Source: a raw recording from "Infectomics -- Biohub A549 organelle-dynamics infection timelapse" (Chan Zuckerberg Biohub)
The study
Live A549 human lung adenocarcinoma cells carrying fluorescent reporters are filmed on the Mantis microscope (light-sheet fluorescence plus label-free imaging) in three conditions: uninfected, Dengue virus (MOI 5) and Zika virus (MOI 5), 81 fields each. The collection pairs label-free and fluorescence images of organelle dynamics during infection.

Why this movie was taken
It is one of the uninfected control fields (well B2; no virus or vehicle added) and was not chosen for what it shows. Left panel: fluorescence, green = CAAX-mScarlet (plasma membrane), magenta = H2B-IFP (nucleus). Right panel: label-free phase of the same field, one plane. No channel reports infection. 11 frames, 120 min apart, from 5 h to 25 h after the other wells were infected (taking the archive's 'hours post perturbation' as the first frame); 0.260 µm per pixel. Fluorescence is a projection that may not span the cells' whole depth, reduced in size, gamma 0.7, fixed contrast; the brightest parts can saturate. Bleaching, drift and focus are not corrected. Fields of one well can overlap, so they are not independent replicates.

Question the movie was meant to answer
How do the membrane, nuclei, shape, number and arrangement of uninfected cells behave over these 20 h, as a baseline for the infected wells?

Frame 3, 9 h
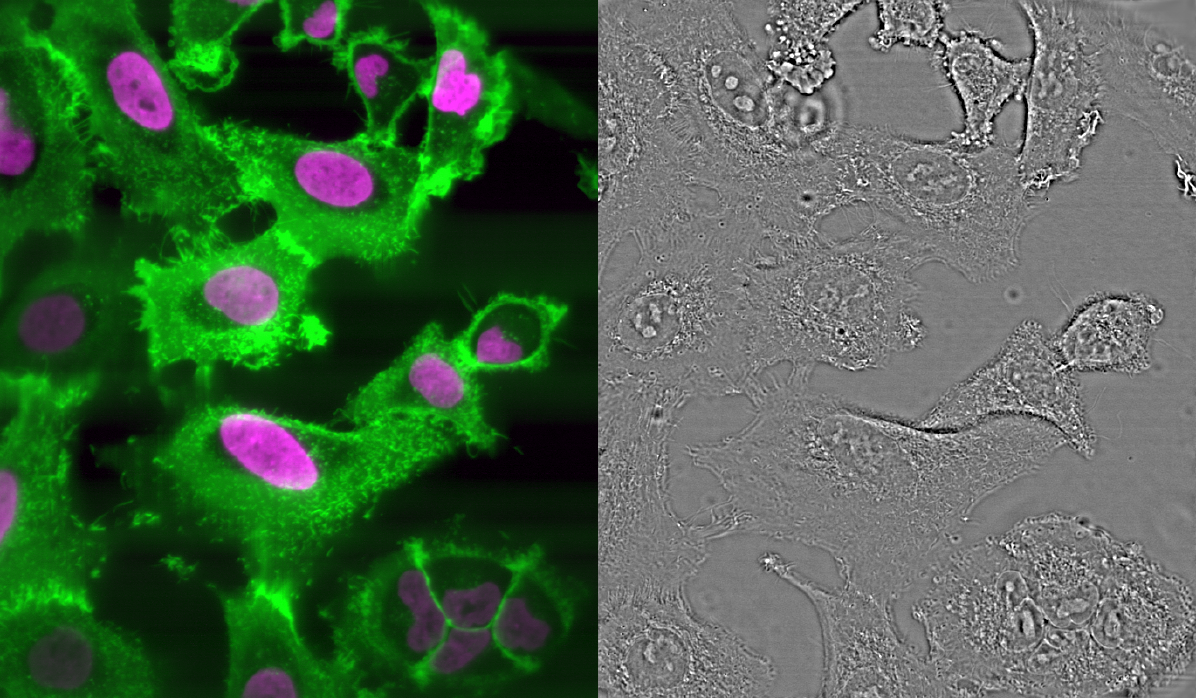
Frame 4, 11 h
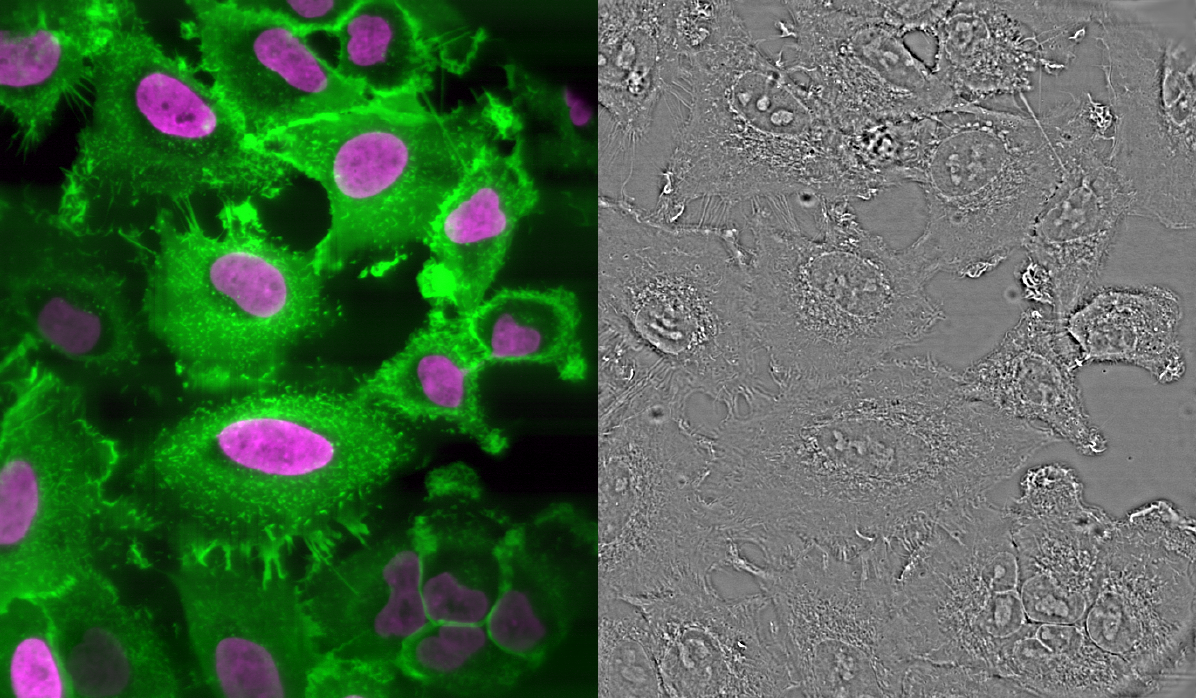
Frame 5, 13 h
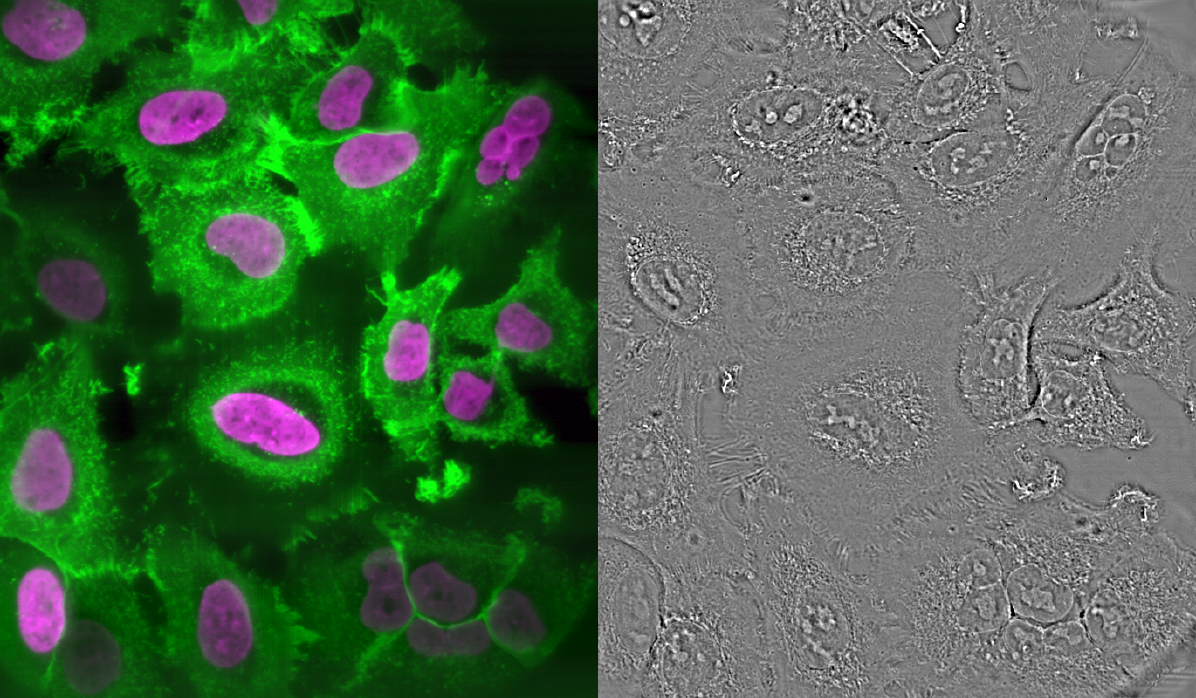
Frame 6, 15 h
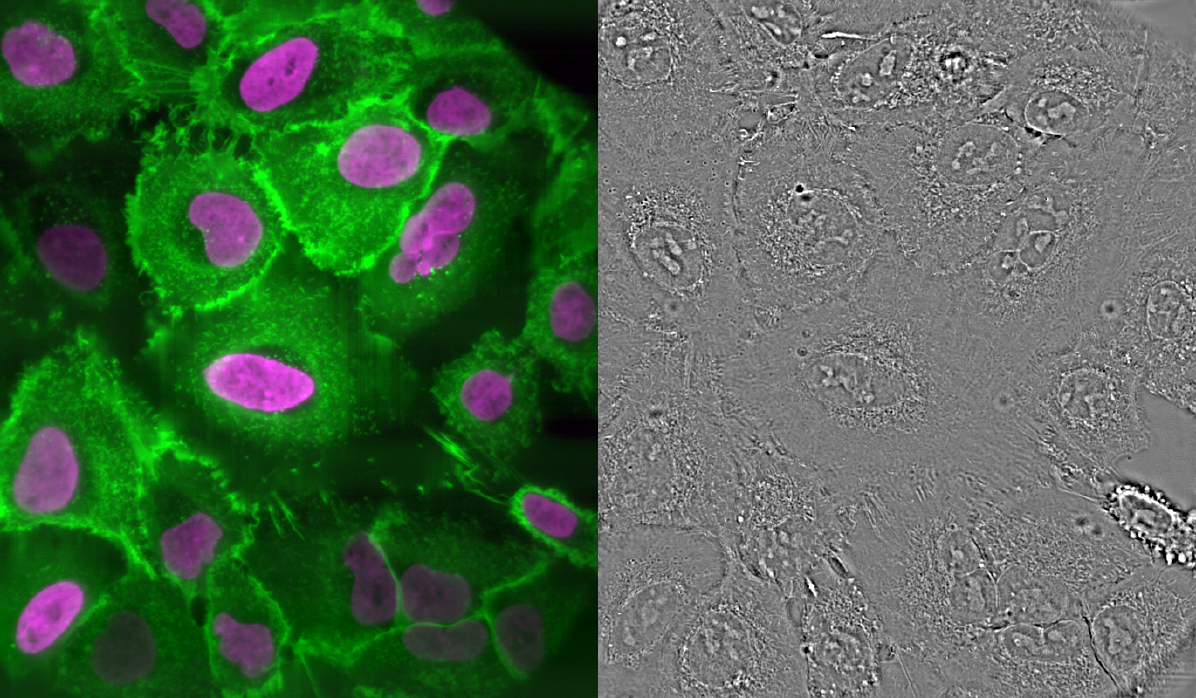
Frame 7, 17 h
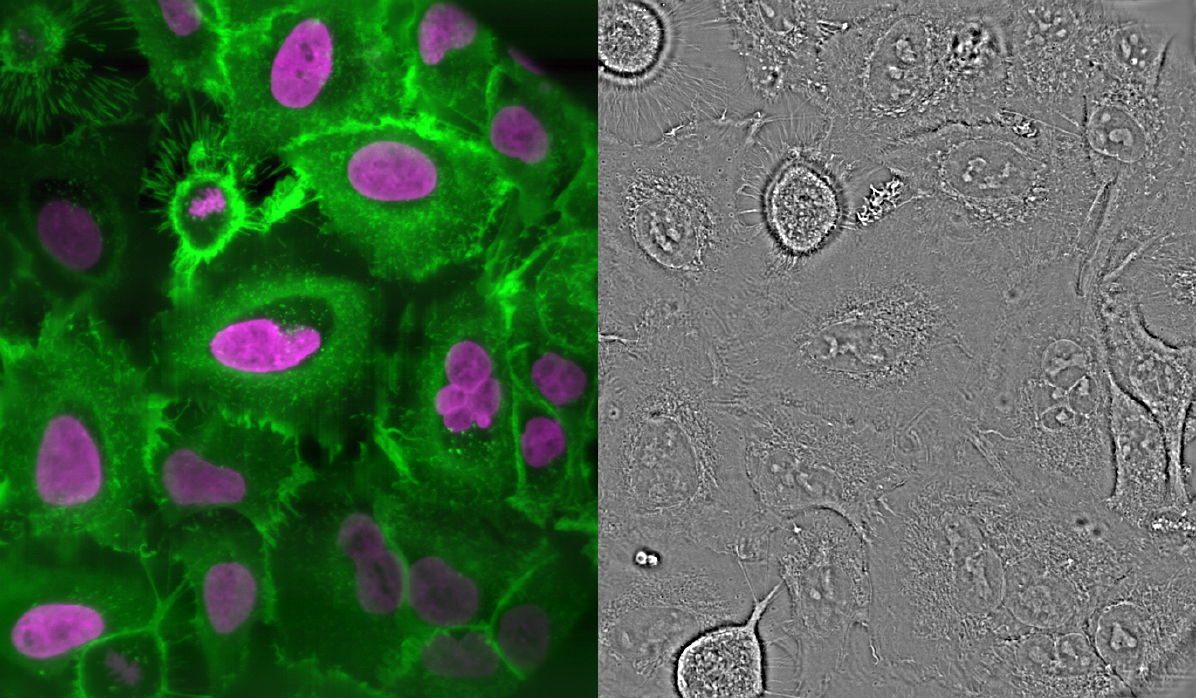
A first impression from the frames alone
An H2B thread ties two motile sisters for about 14 h, paying out and shortening as they crawl. The frames show a thin H2B strand between matched nuclei from 9 h. It was stretched to roughly 15 µm at 15 h, short at 17 h when the nuclei lay close, long again at 19 h and faint at 23 h. Nuclear edges are drawn to points where it begins. Chromatin bridges are known to delay abscission. The unusual part is that the link seems to survive repeated separation and approach in interphase cells, without clear nuclear rupture, death or cell-cycle effect. That it is DNA, and one continuous strand throughout, is inference.

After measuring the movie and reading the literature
DNA-like thread joins crawling sisters, which may reunite
In one pair of daughter cells, born of one untreated lung cancer cell, a thin chromatin-like thread was seen between the two nuclei in all 8 images over 14 hours, and in the last image, 16-18 hours after the division, the nuclei lay pressed together with no clear membrane between them, which may or may not mean that the cells had rejoined.

When chromosomes do not fully separate, a strand of chromatin can stay stretched between the daughter cells and delay the final cut. Did this happen in an untreated A549 cell, and what became of the pair? What is missing comes first: no DNA stain, no midbody marker, no full-depth stack, and images only every 2 h. DNA content, continuity between frames and true reunion are therefore untested.

What is seen holds. One nucleus at 7 h becomes two at 9 h, joined by a thin H2B thread, present in 8 of 8 frames to 23 h in this one pair. Its length follows the gap between the nuclei: 5.6 µm at 9 h, 16.1 at 15 h, 3.2 at 17 h (weakest frame), 11.9 at 19 h, 9.6 at 23 h. Of 539 pair-in-frame comparisons in six movies the ridge test picked this pair 11 times and another once; it missed five of this pair's sixteen views and a thread in the Dengue well, so it is specific but not sensitive. An overlapping field shows the same pair whole. No independent pair repeats the 14 h persistence in four other movies; one Dengue-well pair has a young thread at the end of its film.

The first reader's account must be narrowed: one approach and re-separation, not many; reeling in is not shown; and the outcome was missed. A membrane ridge lies between the nuclei at 17, 21 and 23 h (0.52, 0.48, 0.46). At 25 h it is 0.09-0.13, while nearby borders read 0.37 and 0.65, and other abutting nuclei show 0.27-0.43. This suggests furrow regression 14-18 h after division. Against it, a faint bump remains, the joined nuclei cover 209 µm² against 254 µm² before, so they may overlap, and it is a single frame.

Could the projection have made this? It cannot easily make a thread that starts at nuclear cones in eight frames and two fields. It could hide a tilted membrane at 25 h, flatten slack in the thread so that lengths are minima, and the gamma and reduced size make H2B amounts rough.

No paper accompanies the record. The behaviour is largely known: induced bridges last about 10 h and rarely break when short (PMC7347108), and treated mammary cells kept strings to 21.3 h and became binucleate at 4.6-12.0 h (PMC3343085). New is one untreated A549 pair with measured approach and re-separation, and a possible later reunion. As a baseline, it warns against crediting binucleate cells in infected wells to virus without counting them in controls.

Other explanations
(1) Extrachromosomal H2B without DNA (PMC6912571 reports H2B in the intercellular bridge independently of DNA). For: only H2B is seen. Against: the thread runs from nucleus to nucleus, cone to cone, for 14 h. 0.06. (2) Different cells or threads at different times. Against: wider overlapping field and tracking; 2 h sampling leaves a little room. 0.02. (3) Bleed-through from a membrane fibre. Against: other bright membrane gives no comparable H2B thread. Under 0.01. (4) For 25 h only: one cell or nucleus overlying the other, with a tilted or out-of-depth membrane giving no ridge. For: smaller joined area and H2B, faint bump. Against: membrane visible between other abutting nuclei and between these at 17 h. 0.4.

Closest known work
Nearest: PMC3343085 (opened): H2B-GFP human mammary epithelial cells after bleomycin; nuclear strings still seen 21.3 h after anaphase; binucleation by furrow regression at 4.6-12.0 h (3 of 14 cells). Same: persistent H2B string and late regression. Left as new: an untreated A549 pair, measured approach and re-separation, and a possible reunion at 14-18 h (n = 1). PMC7347108 (opened): induced bridges have a median lifetime of about 10 h, lengthen as interphase cells migrate, show slack and retracting segments, and rarely break if kept below about 50 µm; 36% of breaks had no detectable nuclear rupture. PMC8505897 (opened): bridges may stay unbroken into interphase. PMC8699595 and PMC12217976, opened: breakage or furrow regression as outcomes. PMC12528419 (opened at matched passages): bridged nuclei distorted by tension. PMC8160109 (opened): review. PMC6912571 (opened): DNA-independent H2B in the bridge.

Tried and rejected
Membrane bleed-through: rejected. Identity swap at 15-17 h: rejected with the overlapping field. A fixed amount of chromatin paid out and reeled in: not testable, as the integrated thread signal varies with length and overlap. Repeated cycling: only one clear approach. Bleaching as the cause of thread fading: not supported by field-wide H2B; stretching, fewer halos and focus remain. The 25 h nuclei as a new division or a neighbour: rejected by eye. 'Later than reported' rests only on the papers opened: a last search was refused because the quota was used up.

